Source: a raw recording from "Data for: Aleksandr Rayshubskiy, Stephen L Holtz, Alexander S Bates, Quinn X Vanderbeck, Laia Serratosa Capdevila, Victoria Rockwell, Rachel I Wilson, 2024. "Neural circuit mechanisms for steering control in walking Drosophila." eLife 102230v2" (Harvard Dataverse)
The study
The deposit holds volumetric two-photon imaging of the Drosophila central complex, 177 trials of 60.5 s from four experimental and four control flies. Labels suggest GCaMP6f in E-PG compass neurons and pump puffs (presumably ATP) meant to activate P-EN1 neurons through the P2X2 channel; controls lack the P-EN1 driver. All this is inferred.

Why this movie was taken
It is one trial of many, experimental fly 17, trial 25, not chosen for what it shows. The fly is inferred to be tethered on a ball; walking is not shown. Top: green is inferred GCaMP6f (brighter when calcium rises), magenta the red detector, source unknown. Bottom: green dF/F of the same field, black-red-yellow-white for 0 to 2.7, relative to each pixel's 20th percentile. 250 frames, 0.2421 s each, 0 to 60.5 s. Inferred puffs at 4.8, 21.4 and 38.5 s; substance, dose and site not recorded. Each frame averages 3 volumes of 16 planes, so depths overlap. Smoothed, no motion correction: brain movement can also change dF/F. Neuropil not named, possibly the ellipsoid body seen obliquely; orientation and scale unknown.

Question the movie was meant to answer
Where is the calcium signal in the field, and does it change over time or around the puffs?

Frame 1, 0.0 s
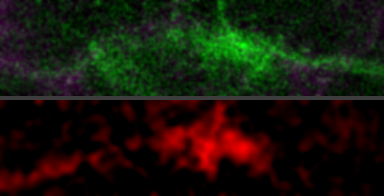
These are probably E-PG compass neurons, whose arbors tile the ellipsoid body and link it to the protocerebral bridge. In other work, recurrent excitation and broad inhibition confine their activity to one bump that tracks heading, while P-EN neurons, excited by E-PG cells and turn signals, feed back with an angular offset and push the bump round the ring (PMC5440168). The experiment presumably tests that push: an ATP puff would open P2X2 channels in P-EN1 cells, and E-PG calcium should then shift or strengthen. The label places this fly in the experimental group, but an unseen turn could move the bump too.

Before the first puff, activity is already uneven. GCaMP is brightest on one side of the arched neuropil, and dF/F is moderately raised there and toward the midline, well below the scale's maximum, so part of the population is above its own resting level. This fits a bump, but overlapping depths in an oblique view keep me from assigning a heading. The two lateral tracts differ: the one beside the bright lobe is bright but barely raised in dF/F, suggesting steady fluorescence from indicator or resting calcium, whereas the dimmer opposite tract is raised, perhaps by calcium in its neurites or by slight brain movement. One frame cannot show whether this pattern is stable.

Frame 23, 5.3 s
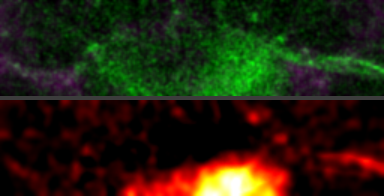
The putative E-PG population goes from a fading, weak pattern to a strong local calcium rise. The initial dF/F activity has largely subsided by about 2 s, and the arch stays near its own baseline until 4.4 s. GCaMP rises along the neuropil's lower edge on the previously brighter side by 5.1 s, about 0.3 s after the inferred puff, and by 5.3 s it reaches the top of the dF/F scale, with a weaker extension toward the other side. The red-channel landmarks hardly move, so gross brain movement is an unlikely cause.

Timing fits P-EN1 excitation recruiting one E-PG sector, with recurrent excitation probably amplifying it. A spontaneous turn or a reaction to the puff itself could do the same. The midline arbors, already quiet, dim further as the low arbors light up, by almost a fifth in raw GCaMP, which suggests that shared inhibition is suppressing what little activity they had. Activity appears in the low sector rather than visibly travelling there. The tract beside the active lobe also rises, so its signal is not simply steady, as I suggested earlier; neurites there probably share the calcium increase.

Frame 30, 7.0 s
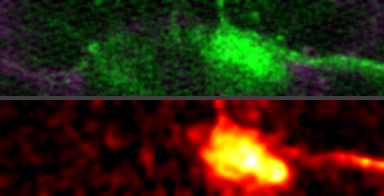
The E-PG activity now moves, passing through adjoining arbors. It holds at the neuropil's lower edge until 5.8 s, weakens by 6.3 s and partly recovers at 6.6 s. It then spreads quickly up into the neighbouring lobe by 6.8 s, and by 7.0 s it is compact there while the lower edge and the extension across the midline have dimmed. Neighbouring E-PG cells are probably being recruited as the earlier ones fall silent, as expected of a bump pushed by offset P-EN input and narrowed by inhibition. Raw GCaMP brightens more than dF/F, probably because these arbors have higher resting fluorescence.

A thin process above the lobe lights up and the adjacent lateral tract strengthens, so connected neurites probably share the calcium rise. Red landmarks stay nearly in place, which argues against gross brain displacement. The shift begins about 2 s after the inferred puff, so lingering P-EN1 drive or a later turn could each explain it.

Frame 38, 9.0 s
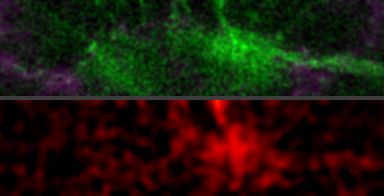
The active E-PG sector first slides further, then fades almost in place, leaving no strong bump in view. Between 7.0 and 7.8 s the arbors at the lobe's lower, lateral end fall quiet first, while those near the base of the thin process and toward the midline stay active, so the shift continues briefly in the same general direction. After a small rebound at 8.0 s, activity spreads slightly back laterally by 8.3 s, then dF/F drops quickly to a weak, diffuse patch by 9.0 s.

No other sector brightens strongly as this one fades, so the population is probably losing drive rather than handing its bump on, though arbors outside the imaged depths could be active. Clearance of ATP and waning P-EN1 excitation would fit; so would slower walking, which lowers bump amplitude in other work. The lateral tract fades too, but the thin process stays raised, suggesting that calcium lingers in its neurites or that some connected cells still fire.

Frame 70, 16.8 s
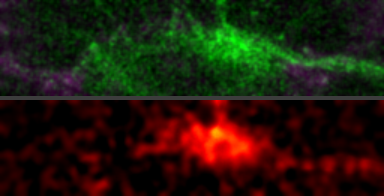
The E-PG population rebuilds a strong bump and moves it with no new puff. By 10.2 s calcium is high across the bright lobe, extending to its lower lateral end. At 11.7 s the active zone spans the lobe and the arbors toward the midline; by 12.9 s only the midline arbors remain strongly active. That broad intermediate stage suggests recruitment of neighbours before the earlier cells fall silent, like a bump travelling along the ring. Activity then collapses by 14.1 s and stays weak until 15.6 s. It returns in the midline arbors, where it was lost, at 15.8 to 16.0 s, and then moves the other way, reaching the base of the thin process and the upper lobe by 16.5 to 16.8 s.

This recovery weakens my earlier idea that ATP clearance explained the fade. Changes in walking, turning or arousal probably contribute, though a lingering puff effect remains possible. Different strands of the lateral tract follow different sectors: the upper and central strands are raised with the lobe at 10.2 s, the lower strand with the midline arbors at 12.9 s. Each strand probably carries neurites of its own group of cells. During the quiet spells, the bump may simply be below detection or outside the imaged depths.

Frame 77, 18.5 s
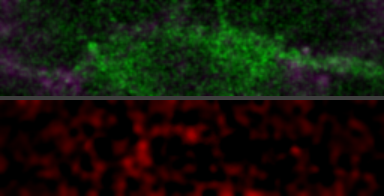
The E-PG population lets this weaker bump drift back toward the midline and then die out. Calcium falls around the base of the thin process by 17.0 s, and by 17.7 to 18.0 s it peaks nearer the midline while the more lateral arbors are weaker. This small shift follows the same direction as the larger movement before 12.9 s, so offset P-EN input during a turn could again be responsible, although the signal is now close enough to the noise that the drift is only tentative.

By 18.5 s almost nothing exceeds baseline, a drop within half a second that suggests firing has largely stopped and GCaMP is following calcium clearance. No other visible sector takes over, so reduced drive, perhaps from slower walking, is more likely than a handover, unless the bump has left the imaged depths. The bright lobe, about twice as bright as the opposite one at the start, is now only about a third brighter, so most of the earlier imbalance came from activity and the rest from higher resting fluorescence. The lateral tract, in contrast, remains bright in GCaMP with little dF/F, indicating substantial resting fluorescence there.

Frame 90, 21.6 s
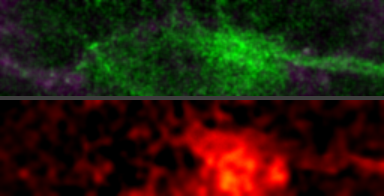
The E-PG population rebuilds a bump before the second inferred puff, then abruptly shifts it back. After near-silence to 19.4 s, calcium rises by 19.9 s from the base of the thin process toward the midline. By 20.7 s it is concentrated strongly in the midline arbors, and a second, more medial process brightens with them, probably neurites of the same sector. Activity is already weaker at 21.1 s. By 21.6 s it has dropped steeply there and spread broadly down the bright lobe, reversing the earlier direction.

Such a fast exchange suggests that midline cells were silenced as lobe cells were recruited, probably by shared inhibition. The switch brackets the puff at 21.4 s and again involves low arbors on this side, as after the first puff, so P-EN1 excitation is plausible. A turn beginning just beforehand would look the same.

In the lateral tract the lower strand stands out while midline arbors dominate at 20.7 s, and the central strand replaces it by 21.6 s. The tract's neurites therefore seem to switch with the active sector.

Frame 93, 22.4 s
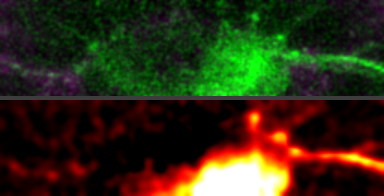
The E-PG population now concentrates its activity strongly in the low arbors of the bright lobe, completing the switch begun at 21.6 s. Most of the rise occurs by 21.9 s, about half a second after the inferred puff; the active zone then widens along the lower edge to 22.4 s, at the top of the dF/F scale, while the upper midline arbors fall below even their usual quiet level. Recurrent excitation probably amplifies the new sector as shared inhibition suppresses the old one.

The first puff ended in much the same place with similar timing, although the arch was then quiet. That strengthens the case for puff-driven P-EN1 input to a fixed sector, as when ATP is puffed onto one bridge glomerulus in other work, but a stereotyped turn to the puff remains possible.

The upper strand of the lateral tract doubles in brightness by 21.9 s and nearly triples by 22.4 s, while the lower strand hardly changes; two spots above the lobe brighten from 22.1 s. These are probably neurites of the low-arbor cells, and in other work E-PG axons do project to the gall (PMC5440168). The tract looks sharper because one strand now dominates.

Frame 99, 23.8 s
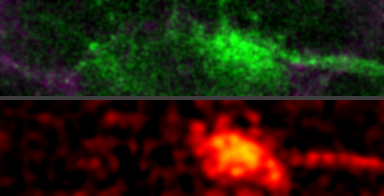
The E-PG population moves its bump back up from the low arbors into the lobe, with a weaker peak dF/F than just after the puff. Calcium along the lower edge is still very high at 22.6 s, then drops sharply by 23.1 s while the middle of the lobe stays active. By 23.6 s activity reaches the upper lobe, and at 23.8 s it is compact near the base of the thin process, with the lower edge almost quiet. The overlap between old and new positions suggests that neighbouring E-PG cells are recruited in turn, not that one sector simply decays.

After the first puff, the bump also left these low arbors for the lobe about 2 s later. This repeat favours a brief imposed displacement followed by return as P-EN1 drive wanes, although a stereotyped turn and counter-turn would look alike. The lower dF/F partly reflects higher resting fluorescence in the upper lobe.

The spots above the lobe and the tract's upper strand dim as the low arbors do, and the central strand becomes the brightest. The tract therefore looks broader because different neurites are active, consistent with a handover to lobe cells.

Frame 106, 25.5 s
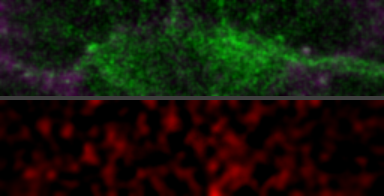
The E-PG population carries its bump slightly further toward the midline, then loses it. At 24.1 s the lobe's lower lateral arbors have dimmed while those medial to the base of the thin process join in at undiminished dF/F, and the process itself is raised, so neighbours are still being recruited. By 24.3 s dF/F has fallen steeply across the whole sector. A weak remnant then sits lower and more laterally in the lobe at 24.8 to 25.0 s and sinks into the noise by 25.5 s, probably through reduced firing and GCaMP's slower decay; its backward drift is too faint to count as a turn.

The first puff's bump also moved medially and was lost about 4 s after the puff. Similar collapses at 14.1 and 18.5 s came long after any puff, however, so waning P-EN1 drive is not required: slower walking, or a bump leaving the imaged depths, could explain all of them. The lateral tract returns to baseline dF/F but keeps its GCaMP, again indicating substantial resting fluorescence.

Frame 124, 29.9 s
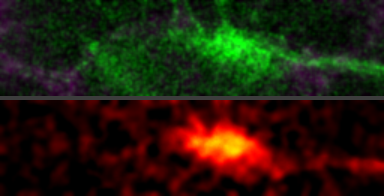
The E-PG population makes one weak, short-lived recovery, falls silent, then rapidly re-forms a strong bump. At 26.2 s calcium rises moderately in the middle and lower lateral lobe; by 27.0 s it is weaker and stretched toward the midline, and by 27.7 s it is near baseline. The lobe is quietest at 29.2 s, yet by 29.9 s its upper arbors, around the base of the thin process and toward the midline, are strongly active. The more medial process and outer lateral tract rise too, probably as connected neurites.

With no visible neighbour handing activity over, the sector seems to ignite in place: returning drive, perhaps from renewed walking, could be amplified by recurrent excitation, although a bump could also have entered from unimaged depths. Because this occurs about 8.5 s after the inferred puff, strong E-PG activity alone is not a puff signature; the low-arbor location remains the more telling feature.

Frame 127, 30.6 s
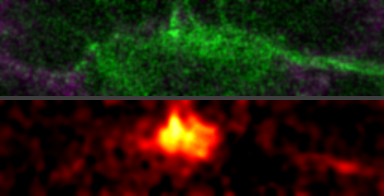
The E-PG population moves its newly formed bump from the upper lobe to the midline in about half a second. At 30.1 s calcium is spread across both sectors with a lower peak; by 30.4 s the midline arbors dominate at higher dF/F, and by 30.6 s the lateral lobe is back at baseline. That brief broad stage suggests that neighbours are recruited before shared inhibition silences the earlier cells. Raw GCaMP is dimmer than at 29.9 s although dF/F is higher, because the midline arbors have less resting fluorescence.

The active process switches too: the lobe-side one dims while the more medial one lights up, so each probably carries neurites of the sector beside it. The lateral tract shows the same handover inside itself, its central strand dimming as its lower strand doubles in brightness.

A similar lobe-to-midline shift ended at 12.9 s, also without a nearby puff. Coming about 9 s after the puff, this one more likely reflects a turn, through offset P-EN input, than direct ATP drive.

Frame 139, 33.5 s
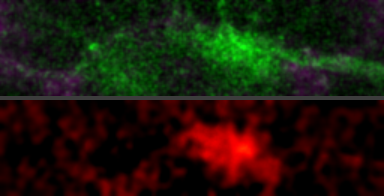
The E-PG population loses its midline bump within about a second, falls silent, then re-forms activity in the lobe. At 31.1 s the peak is lower and slightly nearer the lobe; by 31.6 s dF/F has dropped steeply. A weak remnant lies a little further lateral at 32.1 s and disappears by 33.0 s. So fast a fall suggests that firing nearly stopped and GCaMP followed calcium clearance. By 33.5 s, moderate calcium spans the upper and middle lobe, with weaker extensions to the midline and lower lateral arbors.

The bump returns away from where it was lost, so the heading estimate may have moved lateralward while activity was too weak to detect. The faint earlier drift fits this, but a bump re-entering from unimaged depths, or a fresh ignition, is equally possible. No puff is near, so renewed walking drive is a likely cause.

The lateral tract rises less than at 29.9 s, as the lobe itself does, so its calcium is in keeping with a weaker bump.

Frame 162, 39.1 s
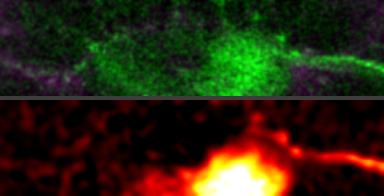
The E-PG population first carries a moderate bump back and forth, then responds to the third inferred puff with a far stronger rise in the low arbors. Activity moves from the lobe toward the midline by 34.5 s, returns lobeward at 35.5 s, and is back near the midline at 36.4 s, perhaps following small turns. It fades there by 37.2 s, leaving only a weak, diffuse lobe signal at 38.1 s. By 39.1 s, about 0.6 s after the puff, the low arbors saturate the dF/F scale, with a weaker extension across the midline, and the midline arbors sink below their usual quiet level, as if inhibited.

All three puffs now end in this sector, although activity beforehand was silent, midline-to-lobe or weakly lobe-centred. A fixed-size turn should displace the bump relative to its start, so this convergence favours P-EN1 drive to a fixed sector, then amplified by recurrence. Two trials from a control fly without the P-EN1 driver show no such repeatable early response to puffs, which points the same way.

The spots above the lobe and the lateral tract's upper strand again brighten, while its lower strand does not, suggesting calcium in neurites of the low-arbor cells. The opposite lobe barely changes.

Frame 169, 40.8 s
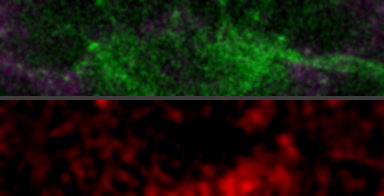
The E-PG population holds its puff-associated activity in the low arbors for about another second, then loses it almost in place. Calcium widens along the lower edge at 39.4 s and stays near the top of the scale at 39.6 s. At 39.8 s the peak is lower and hugs the edge, and by 40.3 s dF/F has fallen steeply to a weak, diffuse patch in the low and middle lobe that fades further by 40.8 s.

After all three puffs, the low arbors lose strong activity roughly 1 to 2 s after onset, consistent with P-EN1 drive lasting about that long. This time no compact bump has moved into the upper lobe by 2.3 s, so the response passes through a near-silent gap where the earlier two passed directly into the lobe. A bump may need walking or heading input strong enough to sustain it.

The lateral tract's upper strand and the spots above the lobe dim with the low arbors, so neurite calcium falls with them.

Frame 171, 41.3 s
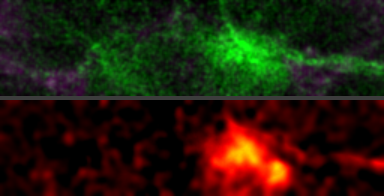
The E-PG population re-forms a strong bump in the lobe within half a second, about 2.8 s after the third inferred puff. From the weak low remnant at 40.8 s, calcium first rises moderately across the middle and lower lobe at 41.1 s. By 41.3 s it is high in the upper lobe, below the base of the thin process, with a second focus at the lower lateral end, while the lower edge between them is weaker. Returning drive was probably amplified by recurrent excitation; the two foci may be parts of one broad bump, with dF/F accentuating arbors that have lower resting fluorescence.

All three puffs are thus followed by lobe activity within about 3 s, but here after a near-silent gap. Such a gap suits a bump regaining strength as P-EN1 drive wanes, though renewed walking could also reignite it, as at 29.9 s.

The central and upper strands of the lateral tract rise too, and the thin process begins to brighten at its base, probably as connected neurites.

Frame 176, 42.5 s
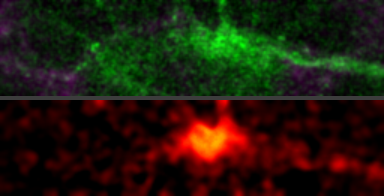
The E-PG population narrows its broad new bump and carries it from the lobe toward the midline over about a second. At 41.5 s the two foci are joined by active arbors, supporting my reading of them as one wide bump, and the upper edge is already recruiting toward the midline. By 41.8 s calcium stretches from the lower lateral end nearly to the midline at a lower peak. At 42.0 s it is strong again around the base of the thin process while the lateral end fades, and by 42.3 s its peak is just medial to that base. Medial recruitment thus precedes lateral silencing, as expected if offset excitation leads and shared inhibition then sharpens the bump.

By 42.5 s activity is weaker but nearly in place, so drive is probably falling. Medial movement followed the first two puffs too, about a second sooner, so it may belong to the return; but similar movements without puffs leave an ordinary turn equally plausible. The thin process and lateral tract stay raised, probably as connected neurites.

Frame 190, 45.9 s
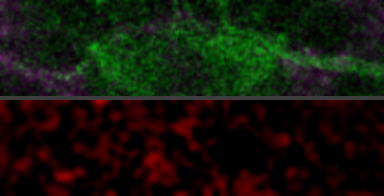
The E-PG population nearly loses its bump, rebuilds it in the same sector, then shifts it back into the lobe and falls silent. At 43.0 s dF/F is weak but still centred between the midline and the base of the thin process, so the falling drive I inferred was only a brief dip: bump strength changed while its position largely held. By 44.2 s activity is strong and wide, spanning midline and upper-lobe arbors; by 44.7 s it is higher still and concentrated medially as the lateral part weakens, consistent with shared inhibition sharpening it.

At 45.4 s the remaining activity is weaker and peaks laterally, in raw GCaMP too, so this lobeward return is more convincing than the faint backward drifts before earlier collapses. By 45.9 s the sector is at baseline and the lobes look similar, without a visible handover.

Five to seven seconds after the puff, changes in walking and turning probably explain this better than P-EN1 activation by ATP. The lateral tract rises and falls with bump strength, probably through shared neurites.

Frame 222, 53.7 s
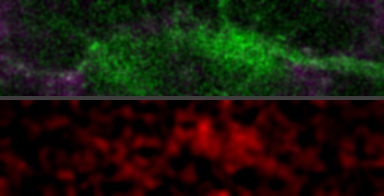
The E-PG population rebuilds a midline bump, lets it waver in strength, then shifts it into the lobe as it dies away. Faint midline activity at 46.2 to 46.9 s is gone by 47.4 s, so drive probably returned too weakly to sustain a bump. By 49.8 s midline calcium is high and the medial process is lit, probably as neurites of that sector. The bump fades by half at 50.5 s, recovers almost in place by 50.8 s, and weakens again by 51.5 s. Between 51.8 and 52.2 s it spreads into the upper lobe, and it is nearly gone by 53.2 s, with only a weak signal in both sectors at 53.7 s.

The brief dip without displacement suggests that drive to the network fluctuates while the encoded heading holds. The later shift takes about half a second, like the one at 30.6 s but in the opposite direction, so a turn through offset P-EN input would fit; drift of a weakly driven ring network is also possible. Lobeward shifts also preceded several earlier fades, so the pattern may be real, although the lobe's brighter resting GCaMP makes a remnant there easier to detect.

The low arbors stay quiet more than 11 s after the last puff, which keeps their strong activation tied to puffs. The lateral tract's lower strand rises with the midline bump, then dims.

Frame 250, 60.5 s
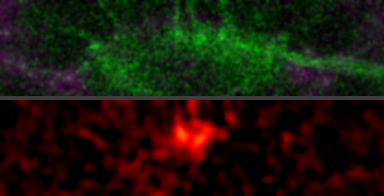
The E-PG population spends most of this interval weakly active, then ends the trial with a moderate, compact midline bump. Weak activity persists across the midline and upper lobe to 55.9 s; a faint midline focus appears at 57.1 s, with a medial process lit above it, but it is gone by 58.3 s. The lobe's dF/F is at the floor then and at 59.3 s, so its cells are near their least active, through lost drive or inhibition from a bump outside the imaged depths. By 60.5 s midline calcium is clearly raised while the lobe stays quiet, and a medial process is lit, probably neurites of the active cells. The bump peaks well below the midline bumps at 20.7 and 30.6 s.

The last puff was 22 s earlier, so renewed walking drive amplified by recurrence is likelier than ATP. The low arbors show no strong activity here, which keeps their strong activation tied to puffs. The lateral tract stays near baseline, including the lower strand that usually rises with the midline, so its signal may depend on which midline cells fire or may not yet have caught up with a bump that is just forming.

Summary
These are probably E-PG compass neurons. In other work, broad inhibition and a feedback loop with P-EN neurons hold their activity in one bump, and offset P-EN input moves it when the fly turns (PMC5440168). Here calcium was usually confined to one sector between the midline and the brighter lobe, and it repeatedly moved, collapsed and re-formed. Within about half a second of each inferred puff (5.3, 21.9, 39.1 s), the low arbors on that side became strongly active while the midline arbors sank below their usual quiet level, as if inhibited. The low arbors held this for roughly 1 to 2 s, and activity appeared in the lobe within about 3 s of each puff, after the third only following a near-silent gap. Without a nearby puff, the bump moved from lobe to midline at 10.2 to 12.9 s and 29.9 to 30.6 s, was nearly lost at 18.5 and 33.0 s, and was back at the midline at 49.8 s and, more weakly, at 60.5 s. Puffs thus probably imposed a brief displacement on a network that otherwise followed its own drive, perhaps walking and turning.

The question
The movie answers this well for place and time. Strong dF/F lies in the brighter lobe, the midline arbors and the low arbors, while the opposite lobe stays near baseline. It changes from near-silence at 18.5 s to a strong lobe bump at 29.9 s and a midline bump at 30.6 s. Around the puffs, strong low-arbor activity recurs at 5.3, 21.9 to 22.6 and 39.1 to 39.6 s, and is not seen far from them. The second switch had begun by 21.6 s and brackets its puff. Brain movement or a focal shift is an unlikely cause, since red landmarks keep their position and sharpness. Other trials support a puff effect that needs the P-EN1 driver: the same fly's trial 34 repeats the low-arbor response, fly 19 repeats a response in its own fixed sector, and 18 puffs in two trials of one control fly evoke no repeatable early response. ATP delivery and walking are still not shown, so the cause remains an inference.

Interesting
First, three different starting states (silence, a midline-to-lobe shift, weak lobe activity) all led to the same low sector. This could mean that P-EN1 drive sets bump position, not just adds a fixed turn. Confidence is moderate to high that the response is tied to the puff and the driver, lower that it works this way. Ball rotation and puffs at another bridge site would test it. The later lobe activity is less certain: it also follows the puffs in trial 34, but in one control trial overall activity tended to rise about 2.5 s after the later puffs, so a delayed reaction by the fly could contribute.

Second, the bump often collapsed within half a second and later returned nearby, as at 42.5 to 44.2 s and 50.5 to 50.8 s, sometimes after slight lobeward drift. Heading might persist while activity is too weak to detect. Confidence is low, because unimaged depths could hide the bump. Whole-ring imaging with walking records would distinguish these.

Third, strands within the lateral tract followed different sectors: the upper strand the low arbors, the central strand mainly the lobe, the lower strand the midline. They are probably sector-specific E-PG neurites, perhaps axons running to the gall, where E-PG cells project in other work (PMC5440168), so the compass map may stay partly ordered along the tract. Confidence is moderate, because the strands are barely resolved and the lower one was flat beside the bump at 60.5 s. Sparse labelling and single-plane imaging of the tract would test it.

